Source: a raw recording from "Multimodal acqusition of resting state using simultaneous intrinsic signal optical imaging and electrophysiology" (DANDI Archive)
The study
The sensorimotor cortex of two anesthetized squirrel monkeys was recorded at rest over 35 sessions, with intrinsic signal optical imaging and a 32-channel linear electrode array running together. The paired data allow spontaneous blood-related fluctuations to be compared with local neural activity.

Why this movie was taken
It is one session of that collection, not chosen for what it shows, and may be uneventful. Adult male monkey W (6 years), array inserted at a motor/premotor site, no stimulus. There is no dye: 630 nm light reflected from the cortical surface is imaged, and single cells are not resolved. Left: a still, contrast-stretched reference photo of surface vessels, repeated in every frame. Right: reflectance change (dR/R); mid-gray is none, darker usually means more deoxygenated hemoglobin, brighter less. Fixed contrast, -0.058% to +0.058%. Harsh black-and-white speckle is likely glare, electrode or noise. The clip covers 0 to 159 s of a longer recording (raw frames 461-780 of 1810, 2 Hz), two averaged per frame, so 1 s per frame. The data were already processed by the authors, apparently filtered to slow fluctuations, then lightly smoothed; no motion correction was added. Spatial scale and orientation are not given; the electrode signals are not shown.

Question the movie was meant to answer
Does reflectance vary spontaneously across the cortical surface at rest and, if so, where, how fast and with what spatial pattern?

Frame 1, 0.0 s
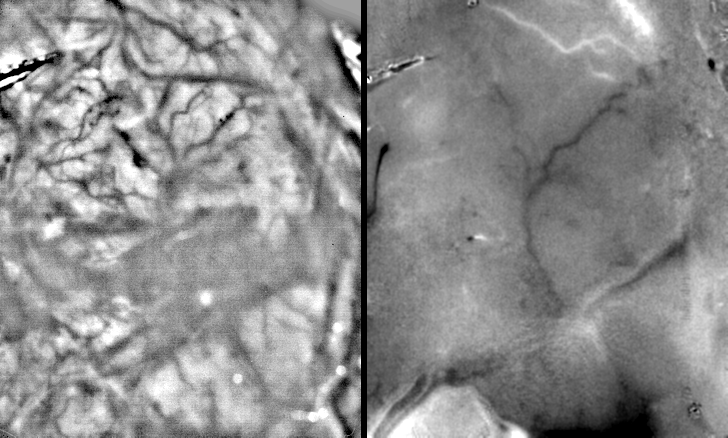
The system is motor/premotor cortex in an anesthetized squirrel monkey, with no task or stimulus. Neurons and glia lie beneath a pial network in which arteries feed penetrating arterioles and capillaries, and veins collect the blood. Active neurons raise oxygen use and also signal, partly through astrocytes and interneurons, to arteriolar smooth muscle, so local flow usually rises and washes out deoxyhemoglobin over seconds. Arterioles also oscillate on their own at around 0.1 Hz (vasomotion), and blood pressure and breathing add shared fluctuations. At 630 nm deoxyhemoglobin dominates absorption, so this recording asks how blood oxygenation and volume wander at rest; without the electrode signals, neural origin can't be assigned.

At this moment the parenchyma sits close to its baseline, with only broad, weak differences between regions, while the large vessels depart more clearly. A long branching vessel is darker than the tissue around it, consistent with a vein carrying more deoxyhemoglobin. A thin branching vessel elsewhere is brighter; it is dark in the 630 nm reference photo, where oxygenated arteries should be faint, so it is probably a vein holding better-oxygenated or less blood. Another vessel has paired light and dark edges, which could mean slight tissue movement rather than hemoglobin change. The strong light and dark areas at the margin may be optical. Bright and dark areas balance almost exactly over the field, so a change shared by the whole cortex has probably been removed. One frame can't yet show rhythm or spread.

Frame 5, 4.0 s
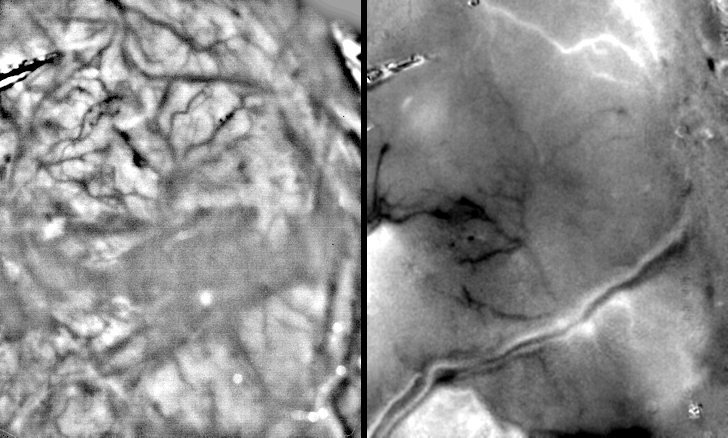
The cortex is shifting its blood oxygenation and volume vessel by vessel, not as one sheet. A small branching network that sat near baseline darkens steadily from about 1 s, with no clear front running along it, and the tissue between its branches darkens too. This probably means more deoxyhemoglobin in a venous territory, through reduced inflow or greater oxygen extraction, although a rise in blood volume would look similar. Over the same seconds the oblique branch of the long vessel that was dark at the start fades almost to baseline, while that vessel's trunk, next to the darkening network, stays dark or deepens; the field margin beside the network brightens. These local differences fit separately regulated arteriolar supplies, perhaps vasomotion. They don't exclude a shared blood-pressure or breathing effect, because the field average stays near zero and opposite signs must then appear somewhere.

The large vessel now shows light margins flanking a darker core along part of its length. That symmetry suggests narrowing, weakening my earlier tissue-movement reading there; elsewhere its edges remain one-sided, so movement is still possible. Slow filtering blurs exact onsets.

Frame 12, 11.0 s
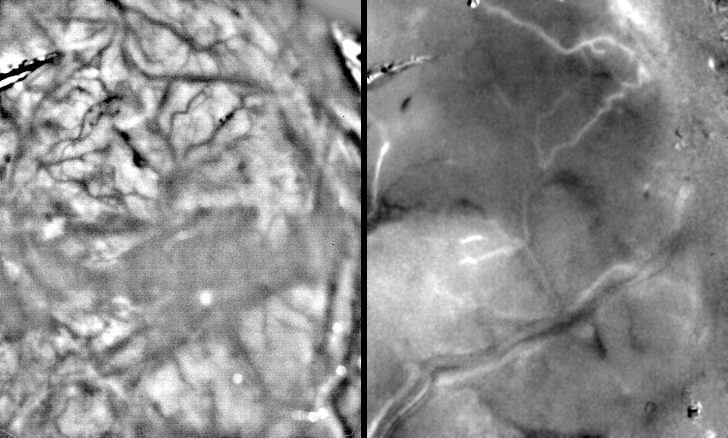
The small branching territory has reversed: after being darkest around 4–5 s, it passes through baseline near 8 s and turns brighter than baseline by 9–11 s, its middle branches and the tissue between them crossing together. This fits inflow recovering and washing deoxyhemoglobin out, though falling blood volume would also brighten it. The reversal is staggered between vessels: one at the territory's edge flips first, by about 6 s, the middle branches follow near 8 s and the lower branch near 9 s, while the main trunk along the upper border stays dark and has only about half faded by 11 s. A late-clearing trunk would suit a draining vein, but that is a guess.

The neighbouring territory does the opposite. Its tissue darkens while a branching vessel within it brightens from about 9 s. That vessel is dark in the reference photo, so it may be a vein still carrying better-oxygenated blood from an earlier moment; an artery narrowing and holding less blood is the alternative. The large vessel's paired light margins weaken and its core broadens in places, as if the earlier narrowing were relaxing. One reversal over 6–7 s is compatible with slow vasomotion, but doesn't yet establish a rhythm.

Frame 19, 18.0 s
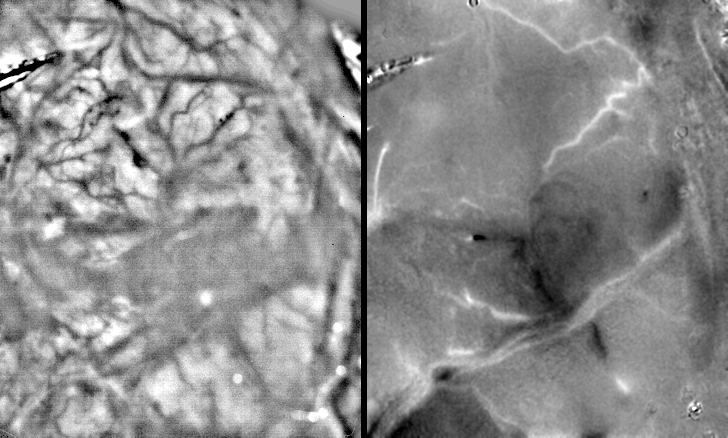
The small branching territory gives up its good oxygenation from one side. Its tissue is brightest around 12–13 s; the part beside the branching tree's trunk falls below baseline by 15 s, the middle by 17–18 s, and the outer lower part only reaches baseline at 18 s. The strongest darkening lies along that trunk and in the rounded tissue on its other side, so deoxyhemoglobin or blood volume is probably rising mainly there, through reduced inflow. The territory above recovers from dark to near or slightly above baseline. Its border with the small branching territory stays put as its contrast flips, as expected if separately regulated arteriolar supplies meet there, although the balanced field average makes some opposition unavoidable. The small branching territory has gone from dark through bright to about baseline in 13 s, which is not yet a full cycle.

One branch near the large vessel remains bright, as does the tortuous vessel next door even after its surrounding tissue recovers, so vessels and parenchyma are not locked together. The large vessel's dark core fades, fitting better-oxygenated or reduced blood content.

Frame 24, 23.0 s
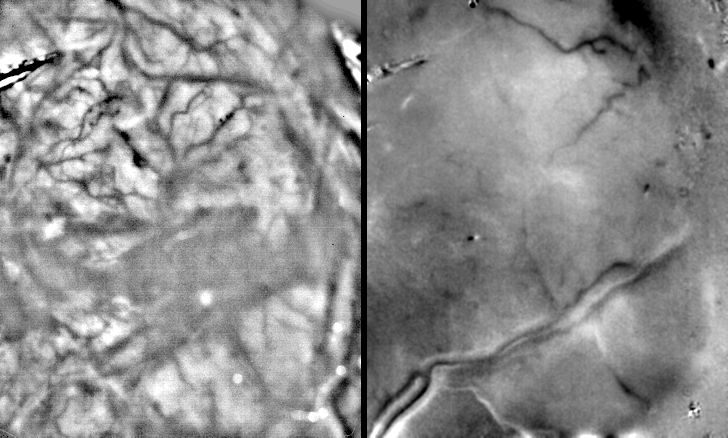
The tortuous vessel takes on more deoxyhemoglobin or more blood while the tissue beside it clears. It fades from bright through baseline at 19–20 s and turns dark, upper segment first at about 21 s and lower branch by 22–23 s, as the neighbouring tissue brightens. Because the vessel is dark in the 630 nm reference, a vein is more likely: it would be passing on, several seconds late, blood from beds that were dark until about 17 s. A dilating artery, holding more absorbing blood while oxygenating the tissue downstream, remains possible and would also mirror the 9–11 s pattern.

The rounded tissue and the trunk beside it clear from about 20 s and reach or pass baseline by 23 s, with the lower trunk still a thin dark line, so inflow has probably recovered there after the dark phase of 18–19 s. The small branching territory does not share this: its lower tissue keeps sinking and lies modestly below baseline at 23 s, so the two neighbours differ in phase again. Along parts of the large vessel, dark margins now flank a light core, the reverse of 4 s, suggesting widening; one-sided edges elsewhere still allow movement.

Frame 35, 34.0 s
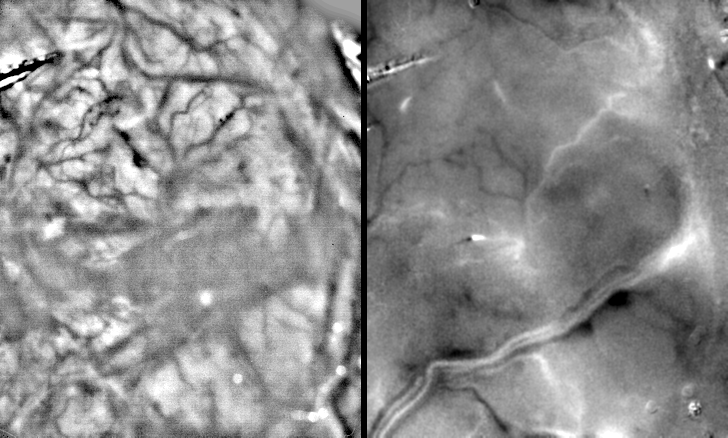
The oblique branch of the tortuous vessel clears again, several seconds after the tissue. It stays dark through 28 s, fades at 30 s and is bright by 32–34 s, while the upper part near the far edge only weakens; meanwhile the rounded tissue territory goes from its brightest at about 27–28 s to darker than baseline. A vein passing on the well-oxygenated blood of 22–28 s would do this, as would a constricting artery with deoxyhemoglobin rising downstream; the opposition of vessel and tissue repeats that of 9–11 s. In the small branching territory the upper and lower branches darken from about 30 s while the middle branch and the tissue beside the trunk brighten, so that territory isn't acting as one unit.

Across the large vessel, darkness begins along a distal branch, fills the territory by 30 s and concentrates at two points on the vessel wall by 32–34 s, as distal tissue brightens. This suggests tributaries delivering deoxygenated blood into a large vein, though a phase shift between regions could mimic flow. Along part of that vessel, light margins return around a darker core, suggesting renewed narrowing.

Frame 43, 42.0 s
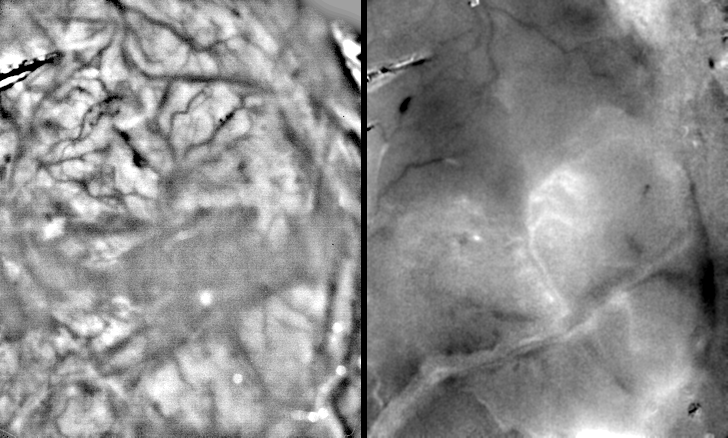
The rounded territory is being cleared of deoxyhemoglobin, probably by recovering inflow. Brightness shifts from the tortuous vessel's oblique branch at 34–36 s to a neighbouring arching branch and their shared lower trunk by 37 s, reaching the large vessel. By 41–42 s the arching branch is weakening, while fine branches, tissue and the trunk are all bright. Vessel and tissue brighten together here, which suits veins carrying better-oxygenated blood toward the large vessel more simply than constricting arteries, though a constriction travelling along arterial branches remains possible.

On the large vessel's opposite side, the dark point on the proximal part fades by about 36 s and the more distal one by 38–39 s, where light tributaries arrive by 42 s. A dark-to-light switch at the same junction supports tributary drainage. Darkness meanwhile builds in a vessel at the territory's far margin. The large vessel's light margins turn dark by 37–38 s, then soften, suggesting renewed widening, but slight movement isn't excluded.

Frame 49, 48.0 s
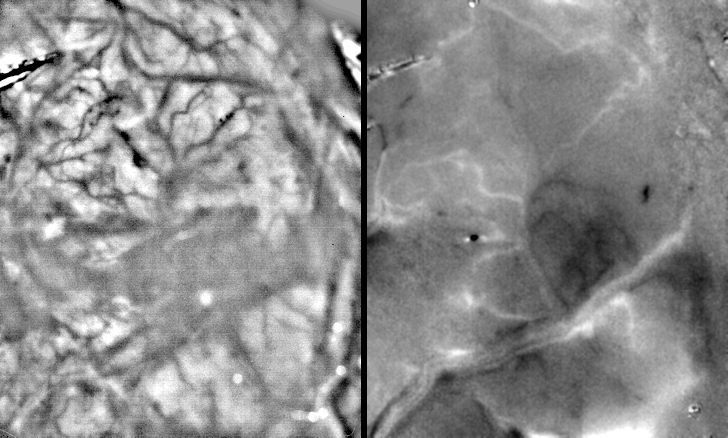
The rounded territory swings from well oxygenated to deoxygenated within about 4–5 s: its tissue fades from 43 s, is near baseline at 45–46 s and darkens first on the side near the large vessel at 46 s, the rest with its fine branches by 47–48 s. Inflow has probably fallen, though more blood volume would also fit. Its bright phases (27–28, 41–42 s) and the onsets of its dark phases (32–34, 46–48 s) are each about 14 s apart, only two repeats so far.

Across its border, diffuse tissue brightness gives way by 45–46 s to sharp bright branches converging on the rim and lower trunk, as the tissue between them dims. The branches hold more of the change than they delay it: the middle branch peaks with its tissue, at about 44–45 s, and only the lower tributary peaks 2–3 s after. Venules collecting oxygenated blood would fit; constricting arterial branches with falling downstream oxygenation remain possible. Farther away, dark vessels at the field's far edge turn bright by 46–48 s, so the phase difference between regions persists.

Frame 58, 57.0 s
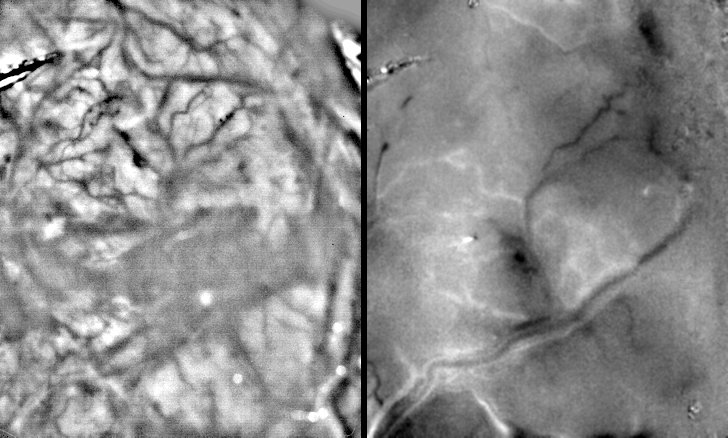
The rounded territory reoxygenates, probably because inflow recovers. Its tissue is darkest around 50 s, fades by 52 s and is bright with its fine branches by 56–57 s; clearing begins on the far side and near the large vessel, leaving a shrinking dark remnant beside the rim at 54 s. This third bright phase comes about 15 s after the last but is weaker, compatible with vasomotion though three phases can't establish a rhythm.

As the tissue clears, the rim vessel and two distal branches darken: the arching branch by 54 s, then the oblique one, which was bright until 51 s, by 56 s. Late drainage of blood from the 50 s dark phase would explain this opposition and suits vessels that look dark in the 630 nm reference; dilating arteries feeding better-oxygenated tissue remain possible.

Just across the rim, a compact patch darkens from about 48–50 s, at first together with the rounded territory, and persists, so the two sides move out of phase only as the rounded side clears. The large vessel's distal segment turns from bright to dark, and tissue beyond it dims.

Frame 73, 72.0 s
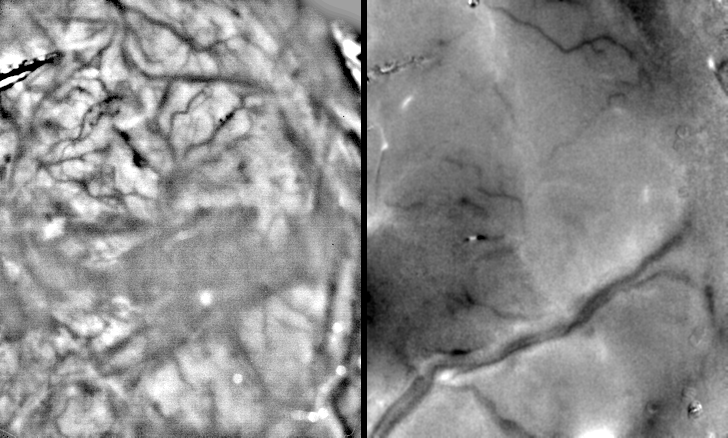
The territory across the rim turns over from well oxygenated to deoxygenated, but not as a unit. The compact dark patch beside the rim fades by 62 s and becomes strongly bright at 67 s, probably as local inflow recovers, while foci and branches farther from the rim darken from about 63 s. Other branches, bright at 57 s, follow and are dark by 70 s, and the distant tissue is broadly dark by 72 s. Vessels now lead tissue, by about a second low in the territory and by more higher up, and the tissue darkens rather than clears. Simple arterial dilation therefore fits poorly here; deoxygenated blood accumulating in venules, or a rising blood volume, fits better.

The rounded territory gets only a faint, patchy dark phase near 67–70 s, some 19 s after the last, before brightening weakly. Its fluctuation is therefore uneven in both timing and size, more like irregular vasomotion than a steady oscillator. On the large vessel's opposite side, a dark tributary stub peaks near 67 s and clears by 72 s as tissue brightens, while a more distal tributary switches from bright to dark.

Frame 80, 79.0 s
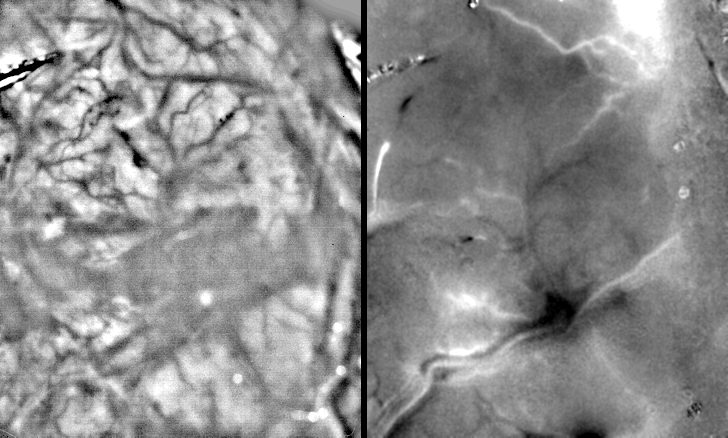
Much of the cortex reverses state together within about 3–4 s, but with opposite signs in neighbouring territories. Across the rim, deoxyhemoglobin is probably being washed out as inflow recovers: the dark foci and branches fade by 74 s, the focus nearest the large vessel brightens from 76 s, and the fine branches farther off follow at 78–79 s. The vessel branches at the field's far edge also go from dark to bright by 77–79 s along with adjacent tissue, which fits veins carrying better-oxygenated blood more simply than arterial constriction.

Where the rim meets the large vessel, a spiky dark patch appears by 76 s and deepens in place. Blood cleared from the neighbouring foci could be converging there, but the patch spreads into tissue, so a local fall in inflow or extra blood volume is as likely. The rounded territory dims next, from its lower edge upward. Light lines replace much of the large vessel's dark core, suggesting altered oxygenation or caliber, though slight movement remains possible.

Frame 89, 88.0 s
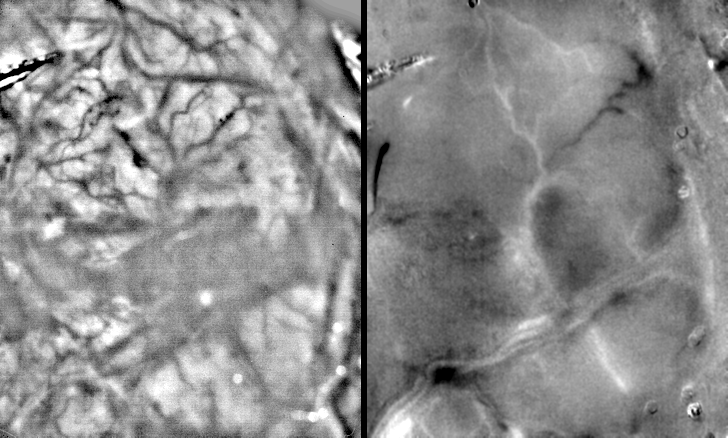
The rounded territory goes through its strongest deoxygenation yet, then recovers. From the spiky patch beside the large vessel, darkness rises through the territory. A looping vessel inside it darkens by 80–82 s, slightly ahead of the tissue it encloses, and most of the territory is dark by 84 s, about 15 s after its weak 67–70 s phase. Inflow has probably fallen across a whole supply domain, though extra blood volume could contribute. This tissue-wide spread makes my idea of blood converging from across the rim less likely.

From 85 s the tissue clears, leaving a shrinking dark remnant inside the rim at 88 s. Brightness meanwhile extends along the vessel leading to the rim by 85–86 s and down the rim by 88 s, as if a vein were carrying better-oxygenated blood toward the large vessel; a travelling arterial constriction remains possible. The oblique branch instead turns dark, tip first at 86 s.

Across the rim, the middle tissue darkens from about 81 s, while the bright branches beside the large vessel last until 85–86 s and their surroundings then darken too. Beside the rim, tissue brightens instead, so that territory also splits internally.

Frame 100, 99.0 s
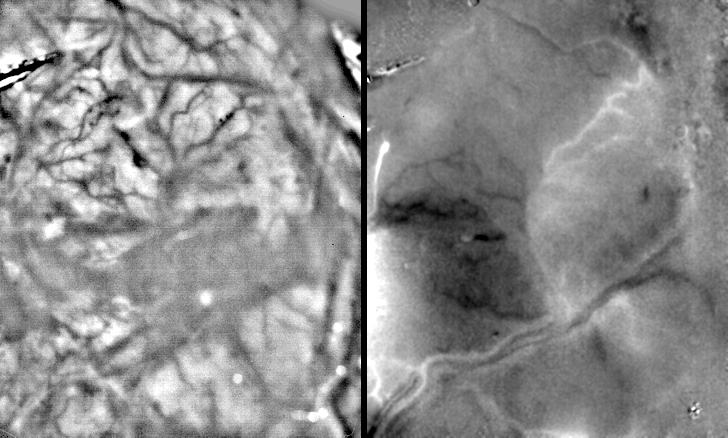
The rounded territory finishes reoxygenating, probably on renewed inflow. Its dark remnant shrinks by 92 s, the looping vessel inside brightens, and the tissue is brightest around 91–92 s before the part near the large vessel dims most, by 96–97 s. The oblique branch lags: still dark at 90 s, it passes near baseline at 91–92 s and is brightest around 96–97 s. Meanwhile, the other vessel leading to the rim fades and darkens in part by 94 s, and the lower rim dims from 92 s while the oblique branch is still brightening. Branches changing in turn fit veins serving different capillary beds, but the oblique branch's well-oxygenated blood doesn't obviously pass down the rim; it may drain toward the far edge, and arterial constrictions remain possible.

Across the rim, most tissue is already dark. Only the strip beside the rim stays bright, until about 92 s, and then darkens too by 96–99 s, with a branching tributary deepening first, by 90 s, so deoxyhemoglobin or blood volume probably rises through the whole territory and the two sides again differ. The intense brightening at the adjoining margin may be optical and could exaggerate contrast nearby.

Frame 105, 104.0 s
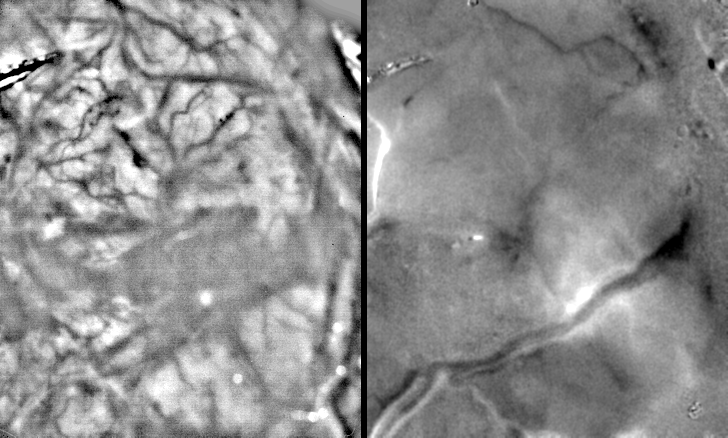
The territory across the rim reoxygenates, probably on recovering inflow: its dark tissue clears between 100 and 103 s, while the branching tributaries stay dark slightly longer, the lower one still faintly visible at 103 s. By 104 s only a small dark remnant sits beside the rim. Tissue clearing a second or so before vessels fits capillary beds renewing first and venules draining afterwards, although the adjoining margin's brightness fades at the same time and may exaggerate the change.

The rounded territory reoxygenates in the same seconds, so the two sides now move together. Its tissue brightens to a peak near 103 s, most strongly where the rim meets the large vessel, probably on a local rise in inflow or as oxygenated blood converges on a venous outlet. Only the branches above go the other way: the oblique branch loses its brightness by 101–102 s, the arching branch turns faintly dark by 103–104 s, and the upper rim darkens. The large vessel's proximal light margins become dark, suggesting widening or slight movement, while a dark wedge deepens at its distal end from 101 s, so its segments don't change as one.

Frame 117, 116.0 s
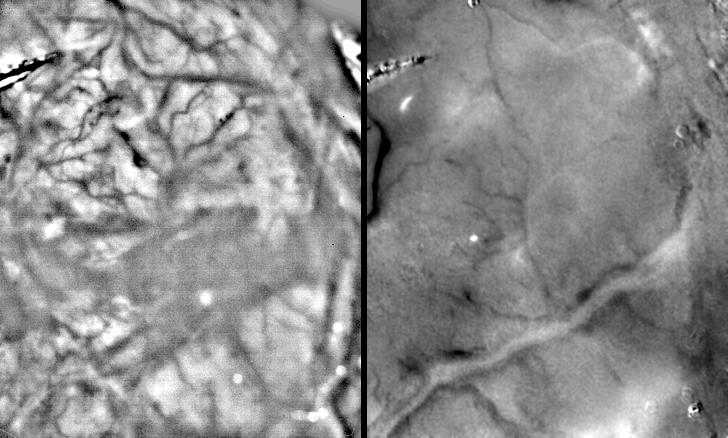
The territory across the rim passes through a full bright phase, tissue and tributaries together. Both rise after 104 s and peak around 107–109 s, when the fine tributaries are sharpest, so capillary beds and the venules draining them are probably carrying the same renewed blood within about a second. The dark remnant beside the rim gives way to a bright focus by 114 s. The upper and lower tributaries then darken from 111–112 s while the middle one is still bright; it follows by 116 s, as the vessel leading to the rim begins to darken. Deoxyhemoglobin is probably returning branch by branch.

In the rounded territory, two branches brighten by 108–110 s and the upper rim, previously dark, follows by 110–112 s. This order would suit drainage toward the large vessel, yet tissue inside darkens until about 110 s before recovering, so constricting arteries remain possible.

The large vessel's dark core turns light and its distal dark wedge clears by 116 s, suggesting better-oxygenated or reduced blood content; on its opposite side, a bright tributary turns dark as distal tissue brightens.

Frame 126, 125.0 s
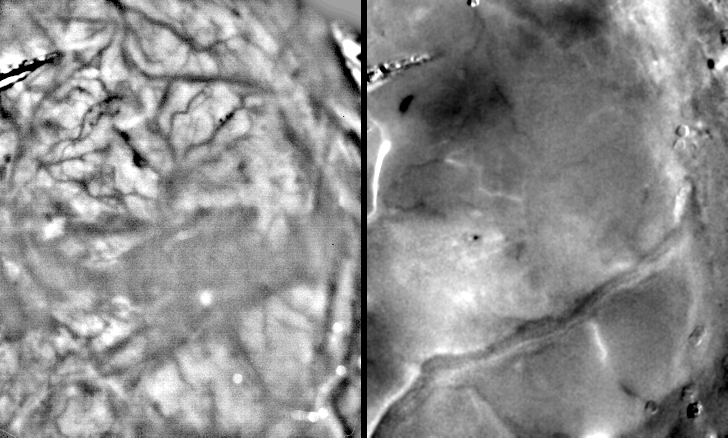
The territory across the rim deoxygenates through its tributaries, then splits into two domains. Several branches and the rim vessel darken together by 118–120 s, probably as venules carry more deoxyhemoglobin. From 119 s brightness spreads from the outer margin toward the rim and large vessel, filling the lower half by 124 s. Inflow is probably recovering there in successive capillary beds, although the margin's own brightening may exaggerate the start. Branches ahead of this front stay dark until about 122 s, some 3 s after the lower tissue begins to clear, as expected if venules clear after tissue. The upper half instead darkens into a compact patch by 124 s, suggesting a separate arteriolar supply.

In the rounded territory, the oblique branch brightens together with the far-edge vessel it meets, peaks around 119–122 s and fades by 125 s; the arching branch barely changes, and the rim stays dark until about 122 s. The oblique branch here behaves as part of the far-edge system, so a vein draining toward that end fits better than drainage down the rim; a constricting artery remains possible.

The large vessel's light core turns dark by 124–125 s, as a tributary stub opposite brightens.

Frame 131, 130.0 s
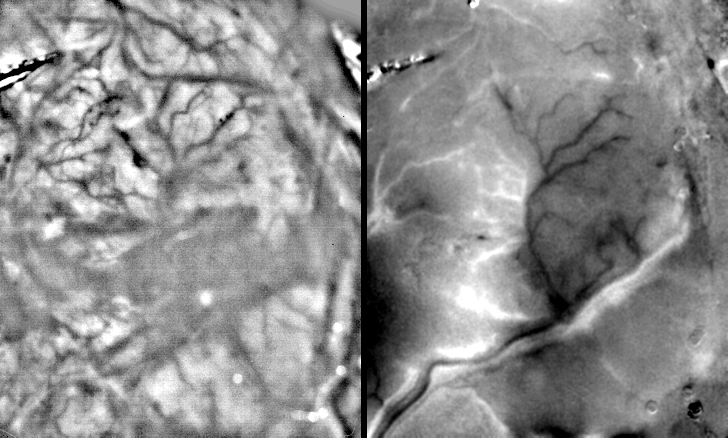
The rounded territory drains increasingly deoxygenated blood while its neighbour across the rim clears. The arching and oblique branches darken from 125–127 s, the rim and looping vessel stand out by 127–128 s, and tissue near the large vessel is darkest by 129–130 s. Reduced inflow fits, with extra blood volume an alternative; simple arterial dilation fits poorly because the tissue darkens too. Across the rim, tributaries brighten from about 124–126 s, and the compact dark patch is nearly gone by 129 s.

The rim stays dark on one side while bright branches meet a light edge on the other. In the large vessel, a dark band continues from the rim's entry, beside a light band that runs on from the distal segment and is joined, at 128–129 s, by a bright tributary from the opposite side. These look like unmixed laminar streams within one vein, each holding its source's oxygenation. This strengthens venous drainage, and my earlier reading of the large vessel's paired margins as narrowing or widening now looks doubtful, though movement may contribute.

